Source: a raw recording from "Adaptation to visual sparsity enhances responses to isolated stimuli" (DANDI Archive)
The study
The authors image genetically targeted neurons of the motion-vision pathways in the optic lobe of living, head-fixed Drosophila by two-photon microscopy while the fly views light and dark patterns. They ask how these neurons adapt to stimulus sparsity, that is, whether contrast changes are rare and isolated or dense.

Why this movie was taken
It is one of many recordings across cell types of the ON (brightening) and OFF (darkening) pathways, not chosen for what it shows. Here L5 lamina neurons (ON pathway) of a 2-7-day-old female express GCaMP6f (split driver R21A05AD; R31H09DBD), brighter when calcium rises. One optical plane. Top: fluorescence, background subtracted. Bottom: change from each pixel's clip median (grey none, white brighter, black dimmer). The clip is one minute (0-59.69 s, 195 frames, about 0.31 s each) starting 9.6 min into a 15 min recording; each frame averages 4 raw frames at a stated 13 frames/s (a conflicting rate of 3 is also in the file), so faster changes are blurred. Stimulus identity and times are not recorded, nor is the scale. Large alignment jumps were undone in 26 raw frames; remaining whole-image jumps are not neural activity. Speckle is photon noise, paired black and white edges may be motion, and faint stripes are stray stimulus light. Orientation may be rotated or mirrored.

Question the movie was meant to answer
Does calcium in L5 neurons change during visual stimulation, and if so where, when and in which direction?

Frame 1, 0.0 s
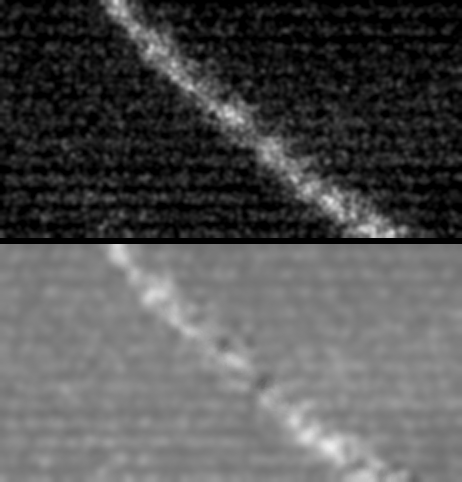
L5 cells, one per visual column, link the lamina to the medulla, so a row of their terminals maps neighbouring points in the fly's view. The single oblique band of GCaMP6f signal is probably such a row, cut through one medulla layer, with its brighter clumps being individual columnar terminals or groups of them. In other work, L5 gets much of its input from L1 in the medulla. L1 hyperpolarizes to light and releases glutamate, which is thought to inhibit its targets through chloride channels, so brightening should release L5 from inhibition, depolarize it and let calcium enter its terminals. L5 then feeds the ON circuits upstream of T4 motion detectors. The experiment asks whether this calcium signal depends on how sparse or dense the contrast changes are.

The terminals begin in a raised calcium state: most of the band lies above its own one-minute median, strongest in the upper and lower stretches and weaker and patchier in between. Such a broad elevation would fit many columns sharing a brightening, or the tail of one, but the stimulus at this moment is unknown. The small dark spots beside bright ones in the middle could be slight tissue displacement rather than columns with lowered calcium.

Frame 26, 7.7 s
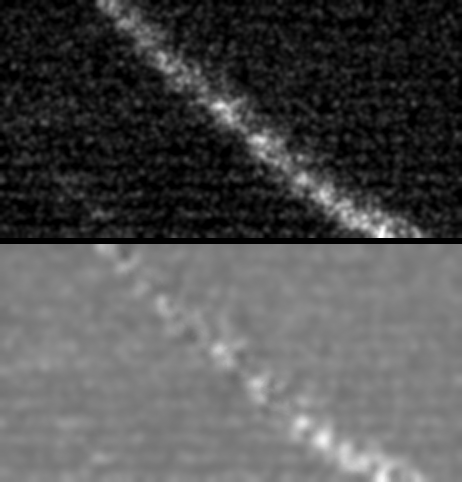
L5 terminals keep a raised calcium level through most of this interval, with frequent partial swings on top of it. The row slips just below its one-minute median at 1.2 s, recovers along most of its length by 1.5 s, and climbs to a peak at 3.7 s. The dips at 5.2-5.5, 6.2 and 6.8 s bring the row as a whole only back to about its median, because the lower terminals stay above theirs. A second peak follows at 7.1 s, about 70% above median. At 7.7 s the lower terminals remain elevated while the upper ones lie near their median.

Shared swings suggest a common drive, probably L1 glutamate rising with darkening and falling with brightening, with calcium entering again before pumps have cleared the last rise. GABAergic C2 and C3 cells also contact L5 (PMC13211874) and could add inhibition. The stronger lower half could mean that its columns view a different part of a pattern. Without stimulus times this remains a guess. The row also slides, so dark spots beside bright ones in the middle are probably displaced terminals, and tissue drifting through the focal plane could add to the swings.

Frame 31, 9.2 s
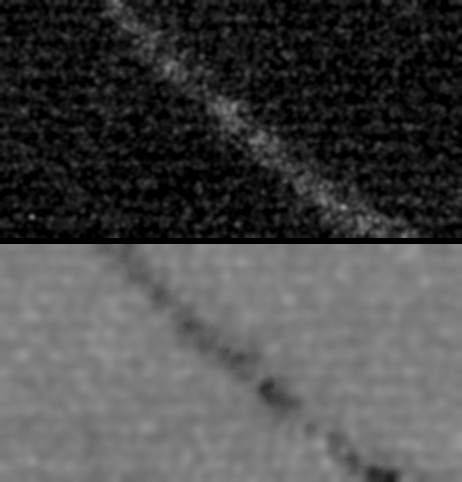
L5 terminals finish a shared calcium rise and then drop together into a low state. At 8.0 s the upper terminals join the already raised lower ones, so the whole row sits above its median. The fall starts in the middle and adjoining upper columns by 8.3 s, while both ends of the row are still high. It reaches the lower terminals last, and by 8.9-9.2 s every stretch is below its median.

The roughly one-second decline suits calcium entry stopping while pumps clear the terminals, with GCaMP6f's own decay adding delay. Renewed L1 inhibition during darkening could stop that entry, as could a brightening response simply running out. Since the median includes active periods, this low may be rest rather than active suppression. The middle-first order would fit columns seeing a change at different times, but a tilted plane slipping out of focus could also stagger the dimming. The band keeps its position, so sideways shift alone cannot explain the loss.

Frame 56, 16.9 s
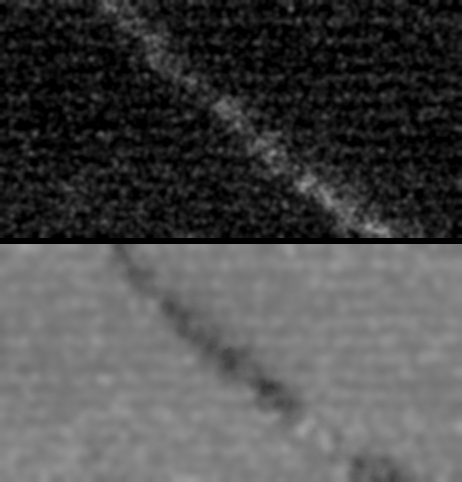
L5 terminals now spend most of their time in a low calcium state, interrupted by two brief, partial recoveries. After sinking further by 9.8 s, calcium jumps at 10.2 s, lifting the middle clumps slightly above their median, and is gone again within about a second. From 12.6 to 15.1 s the row settles on a flat floor at about a third of its median signal. Because this low is deeper than the one at 9.2 s, that state was probably not a resting floor.

At 15.4 s calcium jumps again across much of the row, the upper middle clump and the lowest columns just passing their median, and fades within about 0.6 s. By 16.9 s the upper and middle columns are low while a lower stretch lies near its median. A sudden rise with a slower fall suits a short pulse of calcium entry, probably relief from L1 inhibition, followed by clearance and indicator decay. At 14.5 s the displaced row slides back without brightening, so sideways shift does not set the floor, though a change in depth could deepen it. Stray stimulus light is stronger at 14.5 s, about a second before the recovery; the link is only suggestive.

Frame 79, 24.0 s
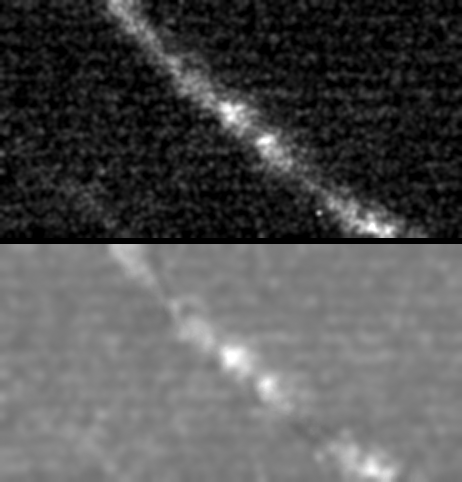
L5 terminals rise strongly twice, with a long low in between. At 17.5 s nearly the whole row jumps above its median and, apart from a dip at 18.2 s, stays up to a peak at 18.5 s, about 26% above median, with the upper middle clump highest. By 19.1 s the upper and middle columns have lost that calcium, and the row is low throughout from 20.9 to 23.1 s; the paired edges at 19.4 s are partly sideways shift. Calcium then climbs over three frames, and by 24.0 s the row is about 37% above median, with two middle clumps well above theirs and the upper and lowest columns also raised.

Those two clumps show the largest swing but are also the brightest part of the row, so they probably contain more indicator or more terminals in the plane rather than receiving stronger input. The stretch just below them shares the first rise but is slightly below its median at 24.0 s, so the columns do not simply share one drive; a focus shift could add to this. Release from L1 inhibition by brightening remains the likely cause, but stray light is strong during the first rise and unremarkable at 24.0 s, so it does not identify a trigger.

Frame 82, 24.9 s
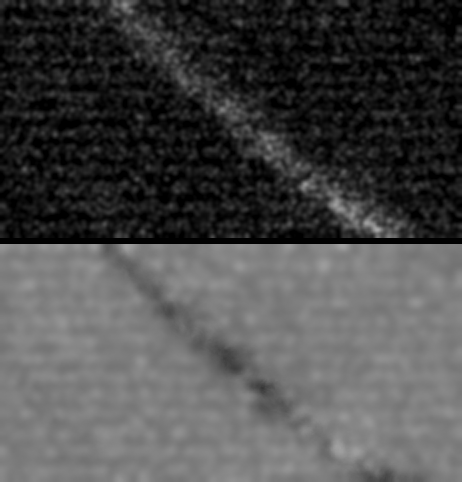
L5 terminals give up the strong calcium rise in under a second. The two middle clumps are already weaker at 24.3 s, much of the row is near its median at 24.6 s, and the upper, middle and lowest columns are below it at 24.9 s. Such a fast fall suits a brief calcium entry that has stopped, with pumps clearing the terminals; renewed L1 inhibition on darkening is a likely cause but remains a guess.

The lower middle clump drops below its median first and the lowest columns last, much as in the fall ending at 9.2 s, so this order may reflect where each column looks. The lower stretch that missed the rise hardly falls, staying near its median, so its drive probably differs. A faint second band running beside and parallel to the row, visible at 24.0 s, is lost by 24.6 s. It is probably the other medulla arbor of L5, which connects with L1 in both layers M1 and M5 (PMC7485980); both arbors losing calcium together would look like this, though a shift in focus would also dim both.

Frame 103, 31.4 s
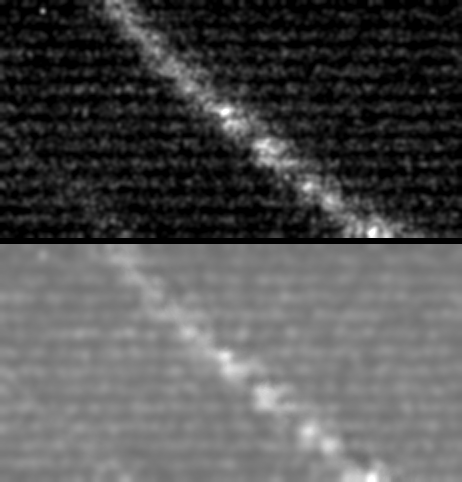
L5 terminals go through four calcium rises in under six seconds, and the last draws in nearly the whole row. Calcium first sinks further, to a row-wide low at 25.8-26.5 s that includes the lower stretch spared at 24.9 s. At 26.8 s the upper-middle columns and both middle clumps jump well above their median; the lowest columns drop again by 27.1 s and the rest by 27.7 s. At 28.3 s the clumps peak again, with the lower stretch only slightly raised. After another shared low at 29.2-29.8 s, calcium rises at 30.2 s with the lower stretch as high as anywhere, sags at 30.8 s, and by 31.4 s almost every column is high.

The lower stretch is therefore not cut off from the drive; it probably receives it at different times, as columns viewing different parts of a pattern would. Jumps completed within about 0.3 s, followed by slower falls, suit repeated pulses of calcium entry, probably relief from L1 inhibition. Stray light is strong at 31.4 s but weak during the 28.3 s peak, so it is a poor guide to brightening. The faint parallel band returns with the highs, fitting L5's second arbor or, less simply, recurring focus shifts.

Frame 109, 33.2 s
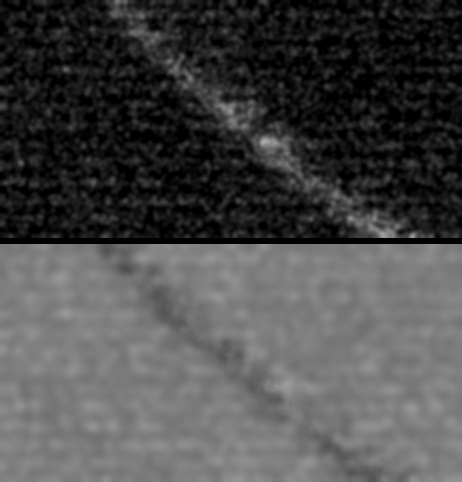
L5 terminals end the row-wide calcium rise in a new order, with the two ends falling before the middle. The upper columns still climb to a strong peak at 31.7 s, but the lowest have dropped below their median by 32.0 s. The upper columns are back near or below theirs by 32.6 s, while the two middle clumps stay high. These then lose their calcium within about 0.6 s, and by 33.2 s nearly the whole row is low, with only a trace left in the lower middle clump.

The falls ending at 9.2 and 24.9 s began in the middle, so the order is not a fixed property of the columns, as I implied; it probably depends on the pattern each column sees. L1 inhibition may return at different times across the row, or the middle terminals may receive longer drive. A simple tilt out of focus would not dim both ends first, though the curved layer moving in depth could.

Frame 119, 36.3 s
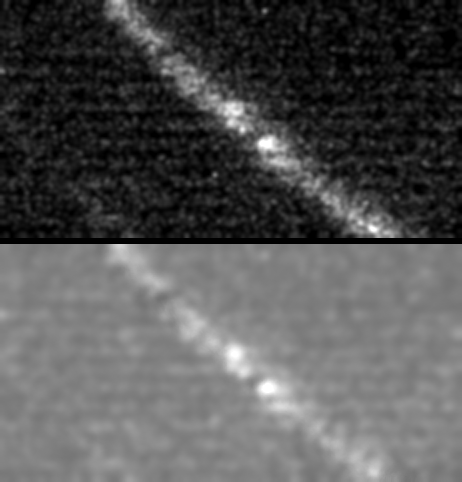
L5 terminals stay mostly low for over two seconds, then calcium jumps along almost the entire row within about 0.3 s. A partial recovery at 34.5 s brings the upper middle clump, the lower stretch and the lowest columns back to about their median, and is gone by 35.1 s. At 35.4 and 35.7 s the row shifts sideways, so the deep dark spots with bright partners overstate the loss, but the terminals themselves are still dim. By 36.0 s the row is back in place and nearly all columns are raised; at 36.3 s the two middle clumps are again highest.

Unlike the peak at 24.0 s, this rise includes the lower stretch, which fits a brightening seen by many columns at once and a shared release from L1 inhibition. The preceding shift may exaggerate the jump, since the tissue could have moved out of focus and back. It does not explain the low itself, which began while the row was in place, and the rise at 17.5 s was as abrupt without any shift. The faint parallel band, probably L5's second arbor, brightens too. Stray light is stronger at 35.7 s, but its earlier mismatches make it weak evidence for a visual trigger.

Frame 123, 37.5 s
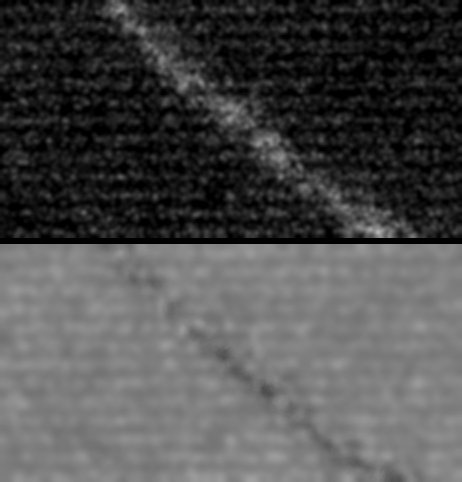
L5 terminals lose the row-wide calcium rise in about a second, again from the lower end first. At 36.6 s the upper columns and the two middle clumps climb a little further while the lower stretch is already sinking toward its median. By 36.9 s that stretch is at or below it, and the upper and middle columns are fading, although sideways shift adds dark edges beside them. At 37.2 s the lowest columns are deepest, with a trace left around the lower middle clump, and by 37.5 s almost every column is low.

This order resembles the fall ending at 33.2 s, so a pattern sweeping similarly across the columns' views, or longer drive to the middle, is plausible. Calcium entry has probably stopped, perhaps as L1 inhibition returns, with pumps clearing the rest. Stray light strengthens while calcium is falling, again fitting no simple brightening response. The faint parallel band fades in step with the row, partly gone at 36.9 s and lost by 37.2-37.5 s, as expected if both are arbors of the same L5 cells; focus change would dim both too.

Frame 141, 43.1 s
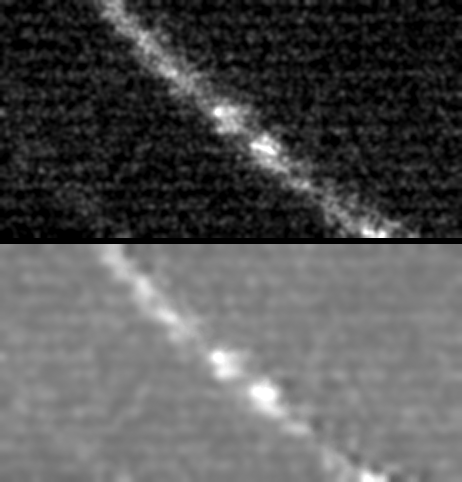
L5 terminals run through two more calcium rises, and the second is the larger. Calcium first sinks to a slightly deeper row-wide low at 38.5 s. At 39.4 s it jumps in the upper columns, the two middle clumps and the lowest columns, while the lower stretch stays near or below its median, as at 24.0 s. Most of the row is back near or below its median by 40.0 s and low throughout by 42.2 s, apart from a small trace in the middle clumps at 40.6-40.9 s. At 42.5 s calcium more than doubles across the whole row within about 0.3 s, and by 43.1 s it is higher still, the middle clumps most of all and the lower stretch only weakly.

The rises since 24.0 s are unevenly spaced, from roughly 1 to 5 s apart, which would fit irregular brightenings briefly lifting L1 inhibition. The jump at 42.5 s happens while the row holds its position, and the pattern of clumps along the row is the same in lows and highs, so these look like calcium changes in the same terminals rather than a new slice of tissue. Sideways shift appears only at 43.1 s, as dark edges along the lower stretch. The faint parallel band, probably L5's second arbor, returns with each rise.

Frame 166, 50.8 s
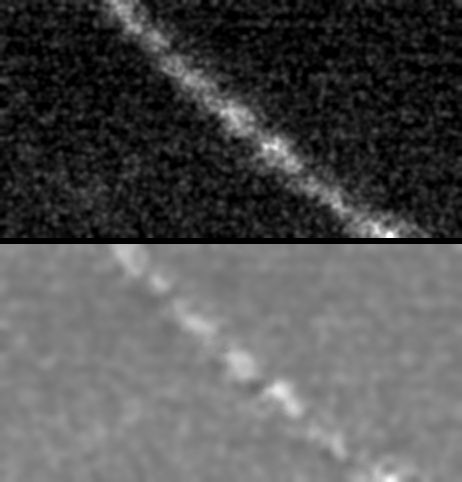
L5 terminals now stay in a raised calcium state, where earlier each rise was followed by a row-wide low. From 43.1 to 47.4 s the row keeps swinging but stays well above its median, strongest at 45.2 s, about 75% above, with the upper columns and two middle clumps highest. The weakest moments, at 48.0 and 49.2 s, bring the row only back to about its median. Calcium peaks again at 48.3 s and most strongly at 50.2-50.5 s. At 49.5 s the clumps lie near their median while the lower stretch, only slightly raised at 48.3 s, is clearly up. By 50.8 s nearly the whole row is moderately high.

Longer or more closely spaced brightenings could keep relieving L1 inhibition before pumps clear the terminals. The exchange at 49.5 s again suggests that the lower stretch is driven at different times. A slow focus change is a weaker explanation, because the same clumps keep the same relative brightness as in the rises before this state began; brief sideways shifts still distort single moments. Stray light is strongest at 47.7 and 49.5 s, close to the weaker phases, so it still does not predict calcium.

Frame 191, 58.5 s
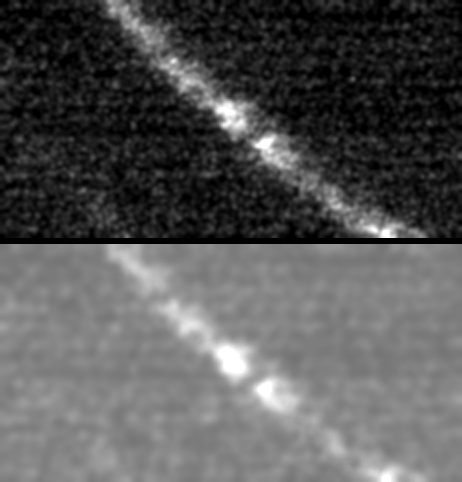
L5 terminals keep cycling on a raised calcium level, but twice they lose it briefly. At 51.1-51.7 s most of the row falls to or slightly below its median, then jumps back at 52.0 s. Calcium peaks at 52.6 s, at about twice the row's median the highest of the minute so far, and again at 53.8-54.2 and 55.4-56.6 s, with only partial dips at 53.2 and 54.5 s. From 57.2 s it drops within about 0.6 s to a row-wide low at 57.8 s, every stretch about 10-35% below its median, and by 58.2 s the whole row is high again. The two middle clumps lead the peaks, while the lower stretch usually rises less.

Closer or longer brightenings could let calcium from one release from L1 inhibition add to the next, or L5's resting level may have shifted; the two brief lows show that the terminals can still drop to or below their median. The row is displaced at 57.2-57.8 s but still bright at the start of that shift, so sideways movement alone does not cause the second low, though a focus change with it could. The faint parallel band fades and returns with the row, as L5's second arbor should. Without stimulus times, L5 calcium clearly appears to vary, but no change can be tied to light or dark.

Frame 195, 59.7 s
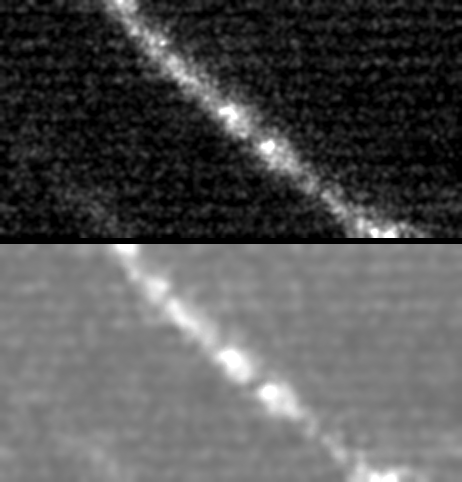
L5 terminals finish the minute in the raised calcium state they regained after the short low at 57.8 s. The two middle clumps hold their peak through 59.1 s, weaken slightly at 59.4 s while staying well above their median, and recover by 59.7 s. The upper columns strengthen by 59.1 s, and the uppermost and lowest columns are clearly high at the end; the lower stretch stays less raised. The brief dip is little larger than frame-to-frame flicker, so I would not call it a separate cycle.

Sustained calcium entry outpacing the pumps would fit continued or closely spaced relief from L1 inhibition. The faint parallel band, probably L5's second arbor, stays bright along with the row. Slow focus drift cannot be excluded, but the clumps keep the relative brightness they have had since about 27 s, which argues against a new slice of tissue. Over the minute, L5 calcium appears to rise and fall repeatedly, often across the whole row. Whether these rises follow brightening, and whether the late elevation reflects denser contrast or adaptation, cannot be told without stimulus times.

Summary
L5 terminals form a row of visual columns in one medulla layer; a faint parallel band is probably the same cells' second arbor. In other work, light hyperpolarizes L1, cutting its inhibitory glutamate release; L5 should then depolarize, admit calcium and drive ON circuits upstream of T4. Here the terminals repeatedly gain calcium, often along most of the row and within about 0.3 s, and lose it over about a second, probably as entry stops and pumps clear it.

Calcium starts high and swings on a raised level until it falls at 8.3-9.2 s. It is then mostly low to 23.1 s, with a floor at 12.6-15.1 s, small recoveries at 10.2 and 15.4 s, and a strong rise at 17.5-18.5 s. Rises follow at 24.0, 26.8, 28.3, 30.2, 31.4, 36.0, 39.4 and 42.5 s, most of them separated by lows. After 42.5 s calcium stays mostly raised to 59.7 s, broken by a drop to or slightly below the median at 51.1-51.7 s and a row-wide low at 57.8 s. Sideways shifts and possible changes in depth distort some of these changes, mainly in the first 26 s.

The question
Partly. L5 calcium very probably changes during this minute, in both directions. The row is high at 0 s, on its floor at 12.6-15.1 s, low at 33.2 s, high at 43.1 s, low again at 57.8 s and high at 59.7 s. Changes are mostly shared along the row and largest in the two middle clumps. Sideways shift alone cannot explain them: the row more than doubles at 42.5 s while holding its position. From about 27 s the clumps keep their relative pattern through lows and highs, which favours calcium over focus. In the first 26 s that pattern differs, so changes in depth may contribute more there. Abrupt rises with second-long falls also resemble the discrete responses in another L5 recording from this study. The movie cannot show whether calcium rises to brightening, falls to darkening or depends on sparsity: stimulus times are missing, and stray light did not predict the rises. Lows below the median need not be active suppression.

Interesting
1. The lower stretch is partly out of step: it misses the 24.0 s and 39.4 s rises, yet rises fully at 30.2 s and outdoes the clumps at 49.5 s. The order in which columns fall also varies. Columns probably view different parts of a pattern. Confidence is moderate; mapping each column's receptive field with timed local flashes would test this.

2. The two middle clumps have the deepest lows and highest peaks in absolute signal, but in proportion to their own brightness they swing no more than the columns just above them. More indicator, or more terminals in the plane, is therefore likelier than stronger input. A calcium-insensitive marker would test this.

3. Calcium stays mostly raised after 42.5 s, and the faint parallel band rises and falls with the row throughout. Both arbors of the same cells following one drive is the simplest reading, and another L5 recording from this study also steps to a lasting raised level. Denser contrast or a shifted resting level could cause it; slow focus drift is less likely but not excluded. Volume imaging with a structural marker, repeated stimuli and grey-screen periods would distinguish these.

